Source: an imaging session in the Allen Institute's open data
# Fast motion quiets most inhibitory neurons in upper visual cortex, but bold, slow motion keeps them down for longer

One might expect inhibitory neurons to work hardest when the eye is driven hardest. In the upper layers of this mouse's primary visual cortex, most did the opposite. Compared with the grey screen just before, nine in ten became more active during a faint pattern drifting slowly. Seven in ten became less active during a bold pattern drifting fast.

The fast pattern was the surprise. The usual explanation for suppressed interneurons is that a second set of interneurons, which favours bold stimuli, inhibits them. That second set was present, but fast motion barely drove it, and activity fell sooner than ever. Meanwhile one cell in eight slowly climbed in activity. When fast motion stopped, the suppressed majority recovered much of their activity within a second. After a bold, slow pattern they stayed down, and their signal still showed the difference ten seconds later.

## The circuit and the experiment

Other work divides cortical inhibition among a few families. Parvalbumin (PV) cells inhibit the cell bodies of excitatory neurons, and somatostatin (SST) cells inhibit their dendrites. VIP cells mainly inhibit SST cells, which inhibit them in return. Layer 1 holds further types, including the slow-acting neurogliaform cells. The families respond differently to gratings: PV and SST cells are excited, VIP and Lamp5 cells (which include the neurogliaform cells) are mixed, and a small class called Sncg is suppressed (Bugeon et al., 2022, Nature).

Here a calcium indicator, jGCaMP8s, was targeted to all inhibitory families in a five-month-old male mouse. Eight planes, each 400 µm wide and between 32 and 278 µm deep, were imaged about 11 times a second for an hour. They held 507 cell bodies, counting cells seen in two planes once. The recording does not reveal any cell's family, so the group names below describe responses only.

The mouse had no task and was free to run on a disc. It saw 1,092 drifting gratings in eight directions, each lasting 2 s and followed by 1 s of grey, plus 28 blank trials. Two blocks varied contrast from 5% to 80% at a drift rate of 1 Hz. Two varied drift rate from 1 to 15 Hz (25 to 375 degrees per second) at 80% contrast. The block types alternated, with six minutes of grey screen at the halfway point. Each grating was logged only as a number, whose contrast or rate was inferred from the orderly pattern of responses. Response sizes are given in points, where one point is 1% of a cell's baseline fluorescence.

## Most cells prefer faint patterns, especially near the surface

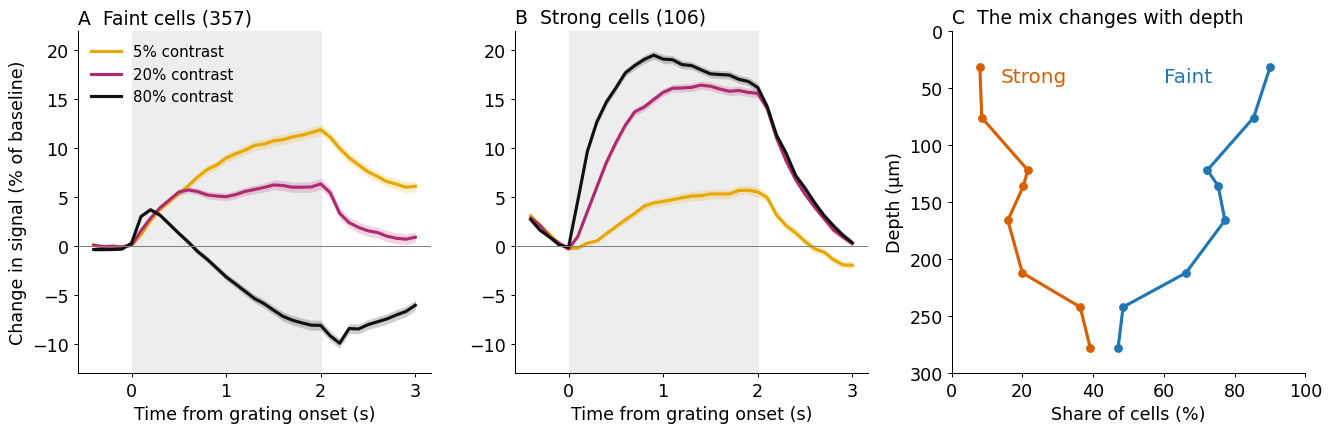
A grating of only 5% contrast raised the activity of 454 cells (90%) above that in the preceding gap, and of 282 (56%) above that on the few blank trials. The first share fell to 72% when all the stray light from the surrounding mesh of axons and dendrites was subtracted. The average cell rose by 8 points at 5% contrast and by just 1 point at 80%.

Two opposed groups lay behind this average. The 357 "faint cells" (70%) were reliably more active at 5–10% contrast than at 40–80%. The 106 "strong cells" (21%) showed the reverse. The groups are the two sides of a continuum, but cells largely kept their places on it: preferences measured half an hour apart correlated at 0.85. Faint cells made up 87% of the cells at 32–76 µm, 72% at 122–212 µm and 48% at 242–278 µm. Strong cells rose from 8% to 38% over the same depths.

Faint cells did detect a bold grating. At 80% contrast they rose by 4 points in the first 0.2 s, fell through their starting level at about 0.7 s, and ended 8 points below it. Their downturn coincided with the rise of the strong cells, which suggests early excitation overtaken by inhibition.

This much resembles known biology. With nearly the same stimuli, Millman et al. (2020, eLife) found that VIP cells prefer low contrast and SST cells prefer high contrast. But VIP cells are only a minority of interneurons, and the preference here covered 90% of the cells in the shallowest plane, within layer 1. It probably extends to other superficial families. The VIP cells in that study also responded almost only to front-to-back motion. The faint cells here responded to all eight directions, with group averages between 7 and 12 points.

## Fast motion suppresses the majority while barely engaging their likely inhibitors

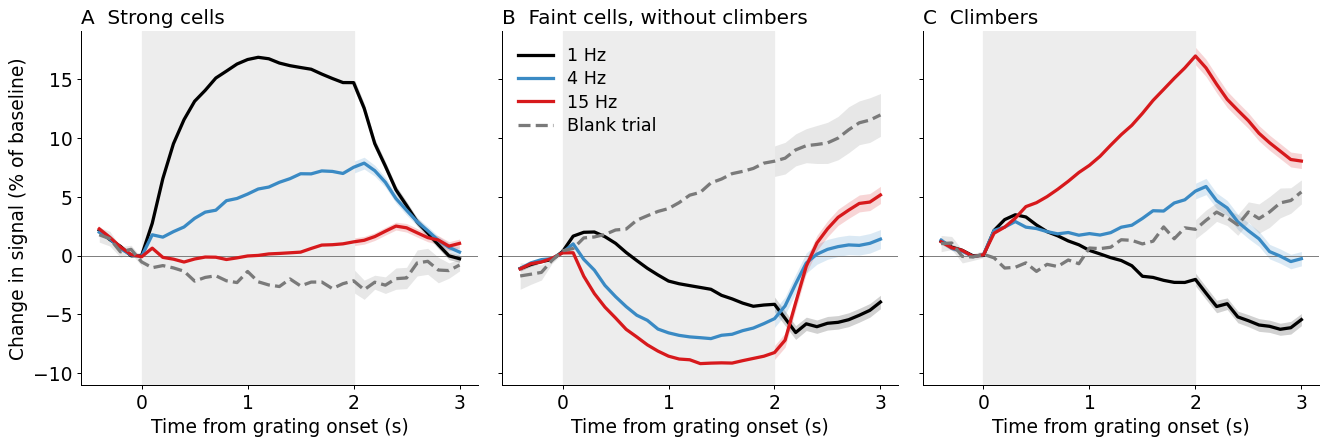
Strong cells lost their response as the grating sped up. Relative to blank trials they rose by 17 points at 1 Hz, 12 at 2 Hz, 7 at 4 Hz, 2 at 8 Hz and 1 at 15 Hz. Of the 106, 98 reliably preferred slow drift to fast.

If strong cells were the only brake on faint cells, fast gratings should have released the faint cells. If fast gratings were simply hard to see, and so acted like low contrast, they should have excited them. Neither happened. At 15 Hz, 361 of all 507 cells (71%) fell below their starting level, and 252 fell below their level on blank trials. Most faint cells skipped their opening burst. Leaving aside the climbers described next, they dropped below their starting level by 0.2 s, half a second sooner than at 1 Hz, and sank by 9 points. Bold gratings are known to suppress VIP cells across drift rates (de Vries et al., 2020, Nature Neuroscience), but here the suppression reached most of the inhibitory population.

Stray light from the surrounding mesh does not explain this. With none of that light subtracted, 386 cells fell; with all of it subtracted, 331 did. The drop was also similar on slow-running and fast-running trials, between 7 and 10 points.

So the strong cells, as a group, are unlikely to be the source of this suppression. The inhibition may come from a few cells, since 27 strong cells still responded at 15 Hz, or from cells that lie deeper or whose firing calcium reports poorly. Alternatively, fast motion may withdraw the steady excitation that keeps faint cells active on a grey screen. The surrounding mesh, which belongs to inhibitory neurons, also dimmed at 15 Hz, though it includes the suppressed cells' own branches. Lost excitation is a guess that only recordings of synaptic currents could settle.

## One cell in eight climbs while the rest are quiet

Sixty-four cells (13%) went the other way, ending fast gratings (8–15 Hz) more active than they began and more active than during slow ones. On average these "climbers" rose almost in a straight line at 15 Hz, gained about 16 points, and were still rising when the grating ended. The typical climber needed 1.2 s to reach half its peak, against 0.3 s for a strong cell viewing a slow grating. The straight line blends two patterns. About half the climbers jumped within the first 0.4 s and then kept growing, while the rest waited more than half a second before starting.

The slowness depended on the stimulus, because the same cells reached half their peak in 0.5 s when shown a faint, slow grating. Indeed, 52 of the 64 were faint cells. Cells that behaved alike in the contrast test thus split in opposite directions in the speed test.

The climb was repeatable. The two speed blocks separately yielded 57 and 55 climbers, with 47 in common, and cells picked in one block rose by 13 to 15 points in the other. Climbers made up 5% of the cells in the two shallowest planes and 17% in the two deepest. Running scaled the climb without being its whole cause: it reached 11 points when the mouse moved below 25 cm/s and 15 points above 50 cm/s.

The early climbers are quick enough to contribute to the suppression of their neighbours, but the late ones are not. These probably receive both excitation and suppression from fast motion, with the balance tipping as the suppression adapts. Responses that grow over seconds are known in VIP and PV cells (Heintz et al., 2022, Nature Communications). Neurogliaform cells fire late and accelerate under steady input (Meng et al., 2023, Journal of Neuroscience). The climbers' scarcity near the surface, though, argues against their being mainly layer 1 neurogliaform cells.

## Suppressed cells recover quickly when fast motion ends

About 0.2 s after a 15 Hz grating vanished, the suppressed cells rebounded. In all, 376 cells (74%) rose at its offset, against 76 (15%) after a 1 Hz grating of the same contrast. Among faint cells other than climbers, the rebound grew steadily with drift rate: none at 1 Hz, then 1.5, 7, 10 and 12 points at 2, 4, 8 and 15 Hz. It was nearly twice as large in the two shallowest planes as in the deeper ones. The mouse tended to slow down when gratings ended, yet the rebound was just as large on the 64 fast-grating trials in which it did not (12 points against 10).

The rebound was a recovery rather than an overshoot. It carried the cells above their starting level, but that level was itself held down by earlier gratings, as their steady rise on blank trials shows. Late in the gap after a 15 Hz grating they were still 8 points below their level at the same moment of a blank trial. Only about ten of the suppressed cells reliably exceeded that level.

Slow and fast gratings therefore both suppress faint cells, but release them differently. After a slow, bold grating they stay down, and after a fast one they spring back. This is a second reason to suspect two different mechanisms. Fast motion may remove a drive that returns as soon as the motion stops, whereas slow motion may recruit an inhibition that outlasts it.

## Faint cells carry the last few gratings forward, far more than strong cells do

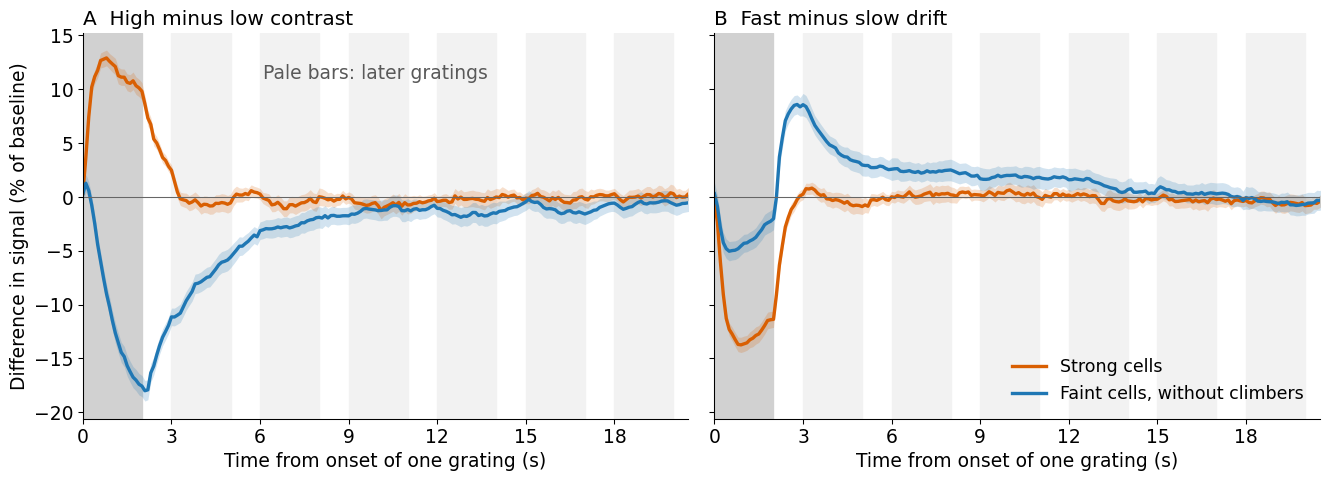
The figure follows the effect of a single grating through the randomly ordered gratings that came after it. A fast grating, compared with a slow one, left faint cells 4.4 points higher during the next trial, 2.3 during the second and 1.8 during the third. That third trial ends ten seconds after the grating disappeared. At that delay 162 cells were still measurably higher after the fast grating and only 10 were lower. The trace was about three times larger near the surface than in the deepest planes.

The difference is best read as a lingering depression after slow gratings. Compared with the few blank trials, a slow grating left the cells 8 points lower in the next trial, and a fast one 4 points lower.

The contrast test points the same way. Bold, slow gratings, compared with faint ones, lowered faint cells by 7.0 points in the next trial and 2.4 in the second. The first of these is substantial. During a faint grating the cells stood at 31 points if the previous grating had been faint, and at 22 if it had been bold.

Strong cells in the same planes responded vigorously and then largely forgot. Their average after-effects were no larger than 0.6 points at any delay, although about half showed small effects of either sign in the next trial. This difference between neighbours argues against a general optical cause such as a change in blood flow. The faint cells' after-effects appeared in both halves of the session and were unchanged when running was accounted for.

Slow fading of the indicator is a more serious rival. Against it, the faint cells' signal could fall with a time constant of about 0.5 s, and the fastest-falling cells held the trace as well as the slowest. In its favour, the trace mostly shifted the cells' overall level and hardly altered the size of their next rebound. A second, slow phase of calcium clearance could do that. The cells' calcium signal holds about ten seconds of history, but their firing may hold less. If firing does follow, a slow membrane current or slow synaptic action could be responsible, and superficial inhibition would be set partly by what the mouse has just seen.

## A fifth of the cells are most active on an empty screen

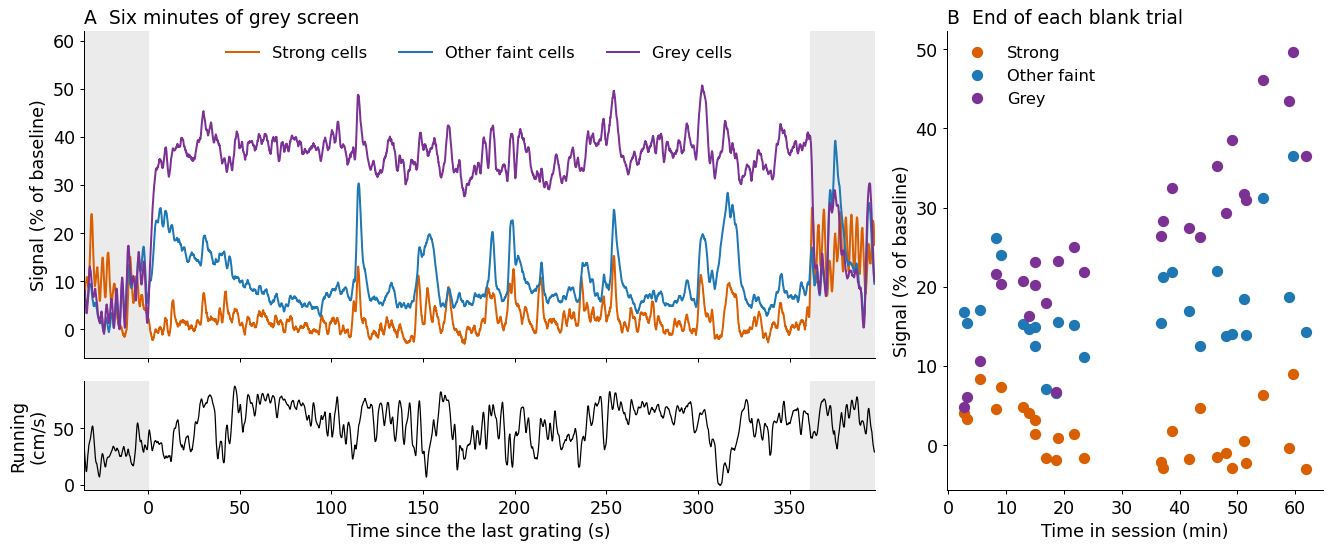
For 105 cells (21%), the six minutes of grey produced more activity than any contrast or drift rate did, averaged over directions. All but five of these "grey cells" were faint cells. When the gratings stopped they rose within seconds from 7 points to about 37, and they stayed there until gratings returned. Their level in this period barely depended on running speed. The other faint cells jumped to 22 points and then faded to about 9 over a minute. The boundary is soft: judged against only the later gratings, 101 cells qualified, and 64 of them were the same cells.

Unlike Sncg cells, grey cells were not simply shut off by gratings. A 5% grating raised them by 9 points, against 4 on blank trials, and in the later contrast block it lifted them almost to their grey-screen level. They are probably faint cells whose activity does not fade once bold gratings stop holding them down.

Their signal also grew through the hour. On blank trials they reached 14, 20, 29 and 40 points in the four successive blocks, while the other faint cells showed no steady trend. The growth was not specific to grey. Their level at the end of 5% gratings rose just as much between the two contrast blocks, from 16 to 33 points, though their floor during fast gratings rose by only 3.

Part of this growth is probably optical. The focus drifted steadily: of 57 cells visible in two planes 14 µm apart, 51 shifted their brightness towards the upper one. The definition of grey cells also favours cells that brightened, and those picked against only the nearest gratings grew less, from 20 to 40 points. Still, 13 of 16 grey cells seen in both planes brightened with the two views added together. The remainder could reflect a gradual rise in excitability during an hour of running and stimulation. Some interneurons do accumulate input until they fire persistently (Suzuki et al., 2014, Frontiers in Cellular Neuroscience), but the link is speculative.

## Vision outweighs running speed, and almost no cell ignores the screen

This mouse ran for 95% of the session, at a median of 40 cm/s. Its running followed the rhythm of the display, averaging 31 cm/s at grating onset and 43 cm/s in the second half of a grating. Even so, speed explained little. For the median cell, the current grating predicted 24% of the trial-to-trial variation on held-out trials. Adding the previous four gratings raised this to about 30%, whereas running alone predicted 1%.

Stopping did matter. On the 15 trials in which the mouse was nearly still, every group was 5 to 8 points less active than the stimulus predicted. Between about 15 and 75 cm/s, by contrast, faint cells changed by less than 2 points. The influence of locomotion seems to be mostly saturated in an animal that runs this much, so all the findings above describe the running state.

On the grey screen the relation even reversed for the faint cells outside the grey group. They produced eight shared bursts in the last five minutes, five of them after marked slow-downs. Their activity was highest about 3 s after speed was lowest (correlation −0.49). These bursts may be surges of arousal, but no pupil or eye record was available to test this, or to exclude a part for eye movements in the responses to gratings.

Hardly any detected cell was indifferent to the screen, though silent cells may have been too dim to find. Even after removing everything each cell shared with its surroundings, 500 of the 507 distinguished among the stimuli. Fewer than 20 had less than 5% of their variation predicted by present and recent gratings. Many of the rest would look unresponsive in an experiment that showed only bold gratings and counted only increases, because they answer those gratings by going quiet.

